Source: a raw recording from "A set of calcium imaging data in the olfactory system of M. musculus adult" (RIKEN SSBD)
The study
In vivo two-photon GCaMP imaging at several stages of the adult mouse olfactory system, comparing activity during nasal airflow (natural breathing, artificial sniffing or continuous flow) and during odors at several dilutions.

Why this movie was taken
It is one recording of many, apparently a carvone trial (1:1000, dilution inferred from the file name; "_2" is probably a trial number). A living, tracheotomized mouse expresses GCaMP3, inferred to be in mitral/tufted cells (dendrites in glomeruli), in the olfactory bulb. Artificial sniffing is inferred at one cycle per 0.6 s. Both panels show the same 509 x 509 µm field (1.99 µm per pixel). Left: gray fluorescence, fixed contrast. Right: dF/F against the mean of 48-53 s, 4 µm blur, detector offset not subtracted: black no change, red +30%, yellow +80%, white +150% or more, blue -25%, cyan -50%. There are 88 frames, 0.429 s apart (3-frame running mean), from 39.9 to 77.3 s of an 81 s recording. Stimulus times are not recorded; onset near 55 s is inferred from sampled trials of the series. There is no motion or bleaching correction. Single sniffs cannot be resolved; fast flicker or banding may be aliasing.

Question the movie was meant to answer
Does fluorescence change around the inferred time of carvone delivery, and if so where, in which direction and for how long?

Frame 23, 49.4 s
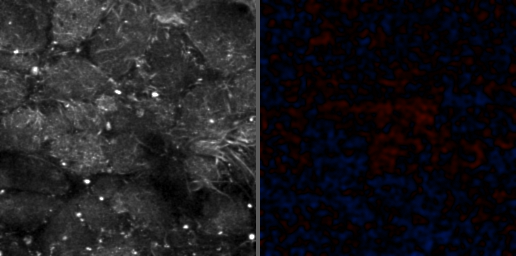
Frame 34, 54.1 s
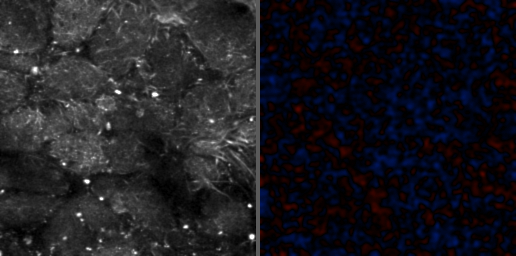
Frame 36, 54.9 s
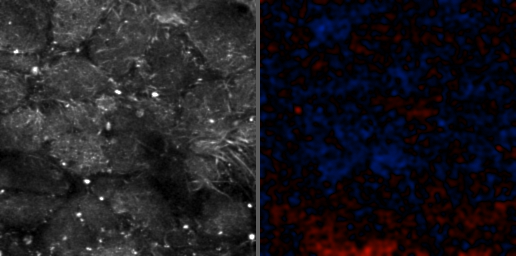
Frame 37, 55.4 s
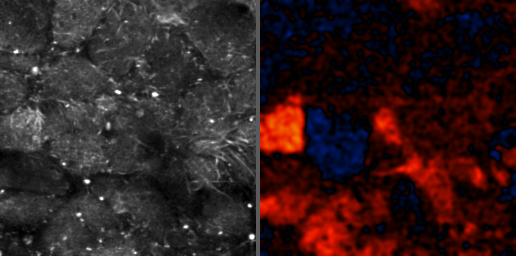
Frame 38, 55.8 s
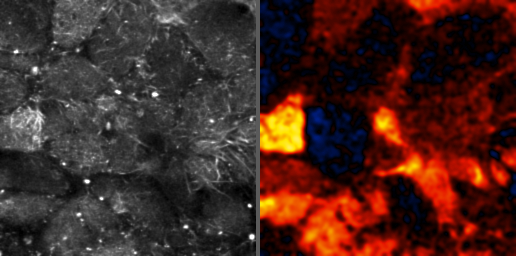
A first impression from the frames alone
Two abutting suppressed units follow different schedules: the lower starts early and releases early, the upper starts late and outlasts the odor. Seen: at 55.4-57.1 s the dip fills the lower unit and a strip next to the edge responder, while the upper unit stays near reference. By 58.0 s the upper unit is suppressed too. At 67.8 s the lower unit returns close to reference as excitation falls, but the upper one stays low, has a clear outline at 69.6-73.9 s, and dips again at 77.3 s after a shallow spell. The upper unit matches the outline that rose alone at 45.1-45.9 s, so it is probably a separate glomerulus. The notes describe the uneven release but not the late onset or the match to the pre-odor unit. Inference: one shared inhibitory signal or uniform dimming would not easily give opposite onset and release order. Two mechanisms are possible, such as fast loss of airflow drive below and slow interneuron inhibition or terminal depression above.

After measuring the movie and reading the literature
Neighboring dimmed glomeruli recover differently after an odor
Two touching patches in a mouse's smell center both dim during carvone; in 3 of 3 trials of one field the lower patch brightens again when the odor response ends and the upper one does not, but the reported late start of the upper patch appeared in only 2 of 3 trials and slow signal drift may explain part of its lasting dimness.

Two tests speak against the strong claim. The late onset of the upper unit is missing in 1 of 3 trials, and its low level after odor exceeds linear pre-odor drift under all fits in only 1 of 3. Tests of mechanism, with imaged input or blockers, and an odor-free control could not be run.

What is seen is narrower. The dimmed area beside the bright edge glomerulus consists of two functional units, separated identically by pre-odor fluctuations in 3 of 3 trials. The strip next to the edge responder belongs to the lower unit. That these are two glomeruli is inferred. When the odor response ends, the lower unit rises by 7.2, 9.5 and 8.2 points, whereas the upper falls by 5.8, 5.4 and 5.3. The upper core then lies at -12.5, -16.1 and -14.2%, the lower at -5.2, -3.7 and -4.9%. This is one pair of units in one field.

The onset claim weakens on inspection. The upper unit is late in the main movie and briefly brighter in Carvone_1, but dims with the lower unit in Carvone_3. In the main movie its dip grows from rim to core, as neighbor light would produce. Similar field-wide excitation across trials means that light alone cannot explain the trial differences; slow ongoing activity is a likely addition, though untested. The upper unit's suppression is also shallower throughout.

A beat at 0.66 Hz, the alias expected for 0.6 s sniffing, gives a hint of mechanism. In the lower unit it falls during odor and recovers in 3 of 3 trials. In the upper unit it stays low afterward in 2 of 3, but not in Carvone_3. Neighbor signal contaminates it during odor.

Could processing have made this? The three-frame mean blurs timing by about 1 s and strongly attenuates the beat, so onset differences near 1-2 s in the main movie are marginal. The 4 µm blur mixes signal near borders. Reference normalization without offset subtraction changes dF/F size and, with drift, the apparent post-odor level. None readily gives opposite steps at release in abutting units, measured from the gray panel in unit cores. The gray panel is itself smoothed and 8-bit.

The lingering dip is not unusual: the edge, top, right-hand and right-edge areas also undershoot. Glomerulus-specific post-odor states are already published (PMC13066794), as are suppression with reduced input (PMC8059884) and airflow-dependent basal activity (PMC13116878). What remains is a modest new case: one abutting suppressed pair with unlike recovery. The source paper was unavailable and may already plot it.

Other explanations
1. Slow decline of U through the recording (bleaching, baseline drift, fading activity). About 40% as a contributor to its low post-odor level. For: pre-odor trends predict the level in Carvone_1 and, for one fit window, in the main movie. Against: Carvone_3 exceeds all predictions; U's failure to rebound beside a rebounding L still holds 3 of 3.
2. Slow synaptic inhibition or terminal depression in U versus lost airflow drive in L (the reader's pair). About 25%; not testable here. For: U stays low. Against as a fixed two-schedule rule: joint onset in Carvone_3.
3. Light from excited neighbors hides U's early dip. About 60% as a contributor. For: rim-to-core gradient. Against as sole cause: field-median peaks are alike (23.7/22.2/22.8%) while U's onset differs, and the Carvone_1 minus Carvone_3 difference fills U.
4. Focus or lateral motion. Under 10%. Structure kept, abutting L behaves oppositely.
5. Scan-line timing or sniff aliasing makes the order. Under 5%: about 0.06 s between units (inference) against seconds; aliasing does create the fast flicker.
6. One glomerulus with two subregions. About 15%. Halves of one unit correlate at 0.91-0.98, U-L at 0.10-0.37.

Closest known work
Nearest: PMC13066794 (opened, passages read). Mouse mitral/tufted glomeruli have long post-odor states; on-responders are suppressed afterwards and inhibited ones may rebound. Same: glomerulus-specific after-effects and undershoot of on-responders. Different: U is below reference during and after odor. Left as new: only the paired comparison of two abutting suppressed units, with the sniff-alias beat, in one field.
PMC8059884 (opened, passages): suppressed mitral/tufted calcium usually accompanies reduced glutamate input; input was imaged there, not here.
PMC13116878 (opened, passages): basal glomerular activity is uneven and partly airflow-driven; no odor-release order in the passages read.
PMC11908152 (opened, passages): suppression heterogeneous and scaling with excitation; no time-course match found.
PMC3610170, PMC6597857 (opened, passages): temporal dynamics, and suppression detection depending on fluctuating baseline.
PMC7335155 (abstract opening in search only): receptor-level antagonism.

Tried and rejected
Fixed opposite onset and release order: rejected, joint onset in 1 of 3. Beat only in L: rejected, U has a weaker one. Consistent loss of U's beat after odor: rejected, 2 of 3. Excess over linear drift in all trials: not met, 1 of 3. U's after-dip as unusual: rejected, four other areas dip. Similar depth of suppression: rejected, U is shallower. Motion and saturation: small. Not possible here: input imaging, drug block, odor-free trial, other animal, raw unaveraged frames.

